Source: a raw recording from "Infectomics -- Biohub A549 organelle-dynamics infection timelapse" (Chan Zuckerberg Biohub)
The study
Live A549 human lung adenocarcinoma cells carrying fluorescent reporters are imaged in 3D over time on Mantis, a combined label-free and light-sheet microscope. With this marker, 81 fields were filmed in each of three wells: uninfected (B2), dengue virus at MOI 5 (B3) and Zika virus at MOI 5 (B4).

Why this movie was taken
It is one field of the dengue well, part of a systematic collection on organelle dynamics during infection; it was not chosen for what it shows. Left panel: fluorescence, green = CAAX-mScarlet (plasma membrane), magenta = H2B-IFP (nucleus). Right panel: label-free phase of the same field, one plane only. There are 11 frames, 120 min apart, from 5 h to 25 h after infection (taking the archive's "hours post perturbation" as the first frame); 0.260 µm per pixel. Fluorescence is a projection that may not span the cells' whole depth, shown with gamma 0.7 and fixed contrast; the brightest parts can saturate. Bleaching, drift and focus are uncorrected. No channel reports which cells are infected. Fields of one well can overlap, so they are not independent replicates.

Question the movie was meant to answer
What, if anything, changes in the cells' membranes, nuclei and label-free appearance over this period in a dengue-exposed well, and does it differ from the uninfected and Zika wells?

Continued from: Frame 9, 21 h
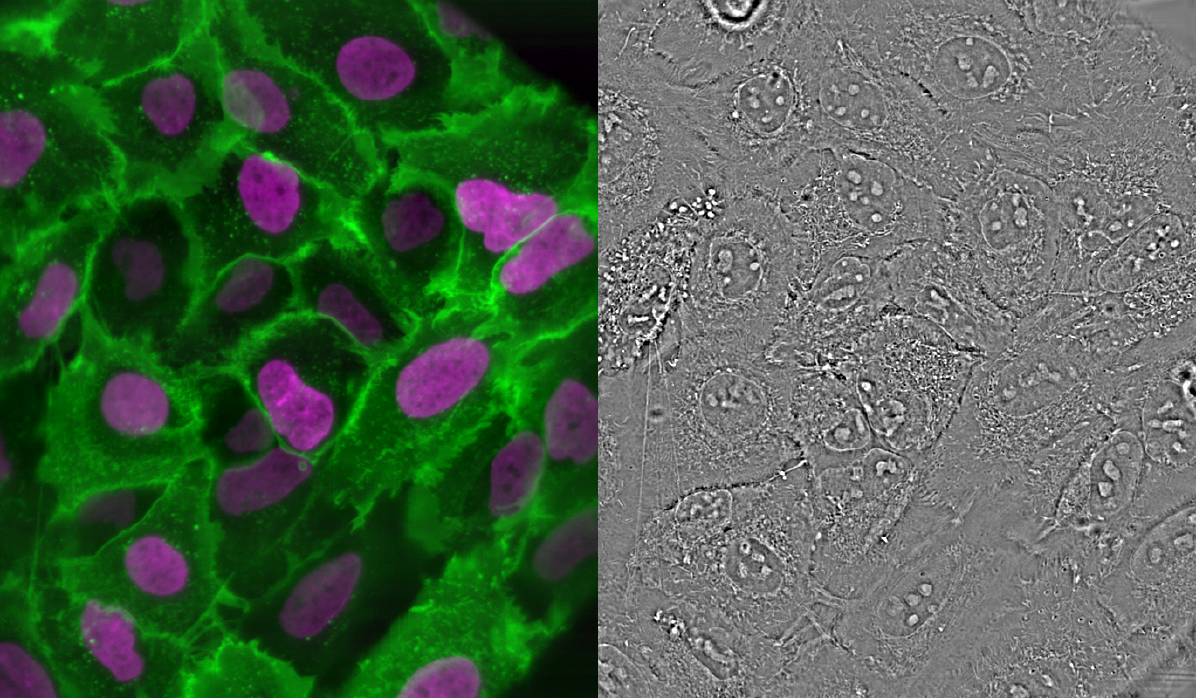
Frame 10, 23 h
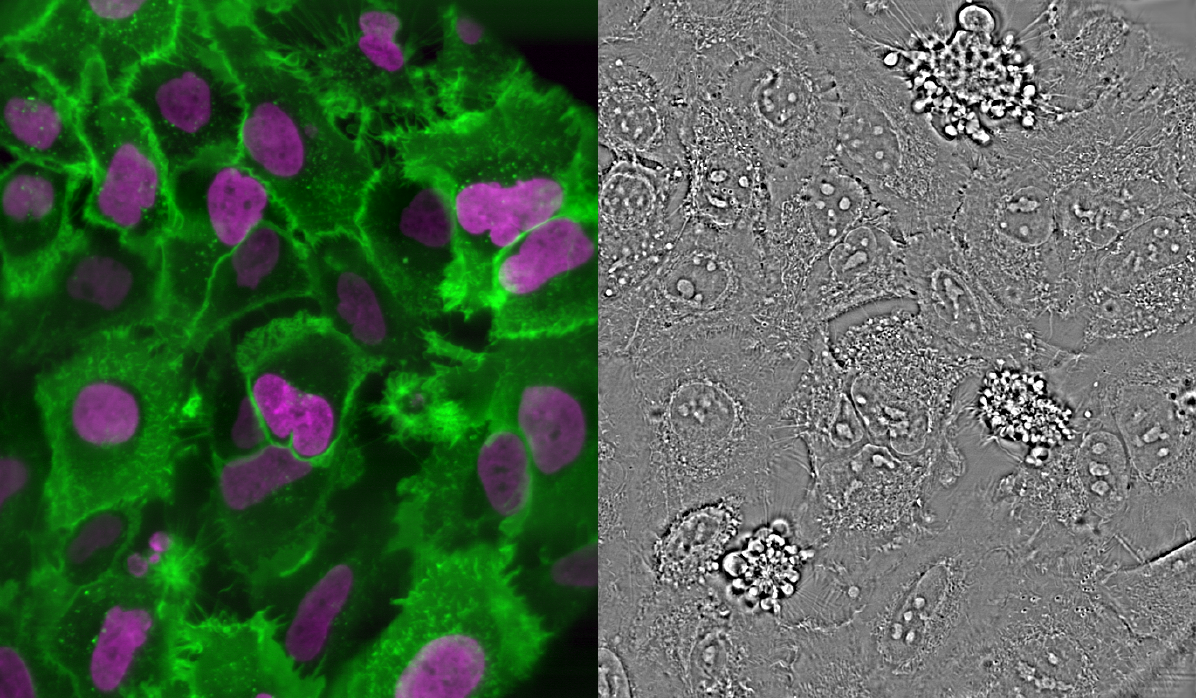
Cell death has become clear for the first time. Three cells that were flat at 21 h, with smooth interphase nuclei and nucleoli, have collapsed into shrunken, densely blebbed bodies, at the upper edge, right of the bright-H2B cell and in the lower-left sheet. Apoptosis is likeliest: contraction squeezes membrane into blebs while adhesions let go, leaving CAAX-rich fibres and patches on the old footprints. H2B has broken into small round pieces in the lower-left cell and is compact and irregular in the upper one; in the third only a faint trace remains, perhaps because its chromatin lies above the projected depth. This blebbing was absent from the confirmed mitoses. The lower-left cell was probably a daughter of the 15 h mitosis, so dying here need not mean that division had failed.

Gaps open beside the central dying cell and above the bright-H2B cell, which has pulled in its upper edge; most neighbours stay flat. The granule-packed left-edge cell has left its place, but a granule-rich cell with an intact nucleus now lies just above and is probably the same one, moved rather than dead.

Dengue activates the unfolded-protein response in A549 cells by 24 h, a stress that can kill if prolonged (PMC2045667), so a viral cause is plausible. No blebbed body appears in three uninfected fields at 23 h, which weighs against imaging light alone.

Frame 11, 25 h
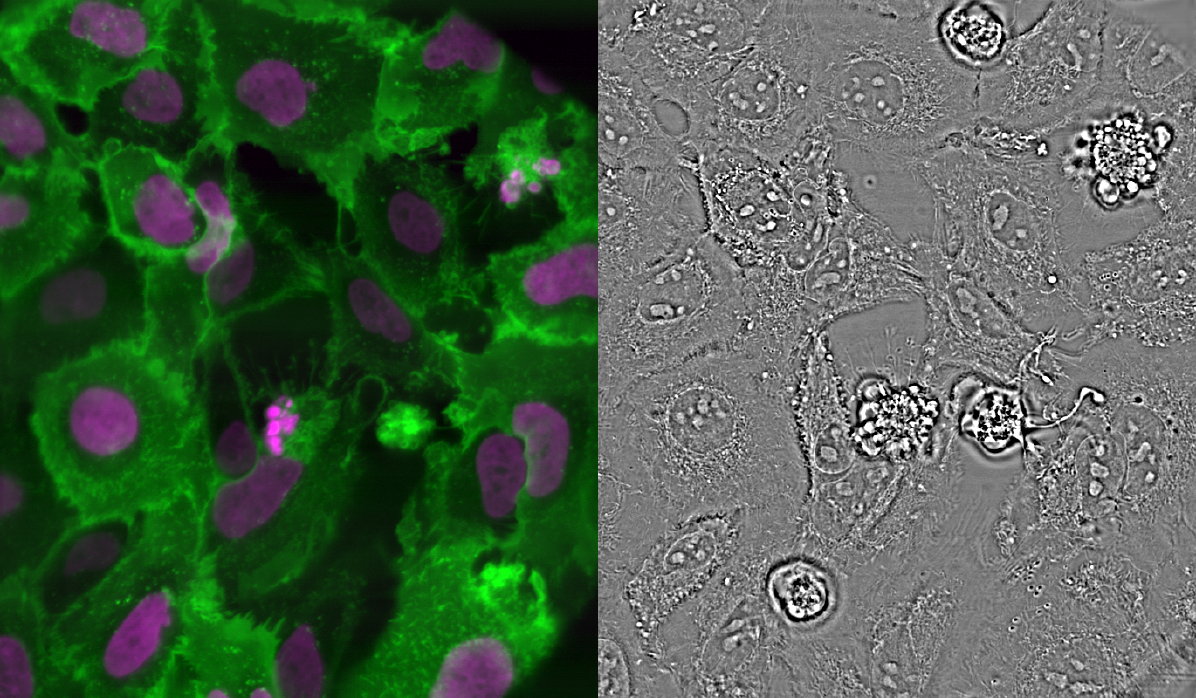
Cell death continues, with two more flat cells entering apoptosis within two hours. The bright-H2B cell and, probably, one of the two adjoining bright-nucleus cells at the upper right are now blebbed bodies. Their chromatin has collapsed into round, intense H2B fragments, and CAAX-rich fibres mark their old footprints. The bright-H2B cell's retracted edge at 23 h was probably an early step of its own death, rather than just sheet repacking.

The three bodies from 23 h have probably progressed from vigorous blebbing to compact, rounder remnants. The central one trails curled membrane processes; the other two show little fluorescence, perhaps because they have lifted above the projected depth.

Survivors have not yet sealed the gaps, and bare substrate has roughly doubled since 23 h: neighbours hold concave, stretched edges, and one nucleus is bent into a crescent against another cell. Most remain flat with clear nucleoli.

Five clear deaths clustered late fit dengue cytopathic effect. A second dengue field also shows cells blebbing from 21 h, whereas three uninfected fields, filmed on the same schedule, show none through 25 h, so phototoxicity alone is a poor explanation. One Zika field has a single fragmented cell from 17 h. The fields are few and the uninfected ones sparser at the start, and no infected cell is marked, so the link to dengue stays likely rather than shown.

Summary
A549 cells form a loose, motile sheet: actin-driven edges open and close gaps, cells divide within it, and damaged cells can detach. From 5 to 11 h, cells migrated and spread over the initial gaps, and several lobed nuclei became smoother. From 11 to 19 h, division dominated. One cell rounded at 11 h and gave two flat daughters by 13 h; another division, of a dim-H2B cell, probably fell between those frames. A prometaphase cell at 15 h had left mitosis by 17 h, when a second dim-H2B cell was dividing; its daughters had re-formed nuclei by 19 h. The third dim-H2B cell rounded by 19 h and had probably given two flat daughters by 21 h. Retraction fibres around the 11 and 15 h cells probably anchored them for respreading.

By 21 h most cells were flat, though one granule-packed cell looked contracted and a body cut off by the top edge since 19 h may have been a first death. Death then became clear: three cells had collapsed into blebbed bodies by 23 h and two more by 25 h, most likely through apoptosis. Chromatin fragmentation was visible in some, and gaps remained beside dying cells. Most survivors kept intact nuclei and nucleoli.

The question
The movie and a few other fields answer the question in part. Membranes, nuclei and phase appearance all change, but until 21 h nearly all of it can be explained by migration, nuclear reshaping and division (11, 13, 15, 17 and 19 h). The clear late change is death at 23 and 25 h: membrane blebbing, CAAX-rich remnants, collapsed or fragmented H2B and refractile bodies in phase. Surviving cells show no consistent nuclear or granule change: granules were present in some cells from 5 h, and lobed nuclei and gradual H2B dimming also occur in uninfected fields, so neither marks infection.

The late death does differ from the control. A second dengue field has two blebbed cells by 21 h, while three uninfected fields on the same schedule show no blebbed or fragmented cell through 25 h. One Zika field has a single fragmented cell from 17 h, and a few of its cells become vacuolated by 25 h. In other work epidemic Zika strains caused little A549 death before 48 h (PMC6912272). This favours dengue cytopathic effect over light damage alone, but infection was not measured, each well is represented by one to three fields, and the uninfected and Zika fields began sparser. Whether dengue and Zika differ is not settled.

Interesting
First, divisions were concentrated at 11–19 h, whereas five clear deaths appeared between 21 and 25 h. A shared stress, probably viral given the uninfected fields, may cross a threshold late. One dying cell was probably a daughter of the 15 h mitosis, so recent division did not protect it. I am confident of the deaths, but not of a link to division in so few cells. Lineage tracking with a caspase reporter, viral-antigen staining at the end and unilluminated controls would test it.

Second, several nuclei lobed at 5 h probably became smoother as cells spread, and others later indented. Cytoskeletal tension or crowding may shape them reversibly, without infection, since uninfected nuclei are lobed too. I am moderately sure, since identities are inferred. Denser 3D imaging with lamin and actin markers, plus myosin inhibition, would test this.

Third, earlier gaps often closed within hours, but those beside dying cells were still open at 25 h. Survivors have probably had too little time rather than lost the ability to spread, because in the second dengue field a gap beside a dying cell at 21 h was largely covered by 23 h. I am only moderately sure. Longer imaging, and laser ablation of single cells in infected and uninfected sheets, would test it.

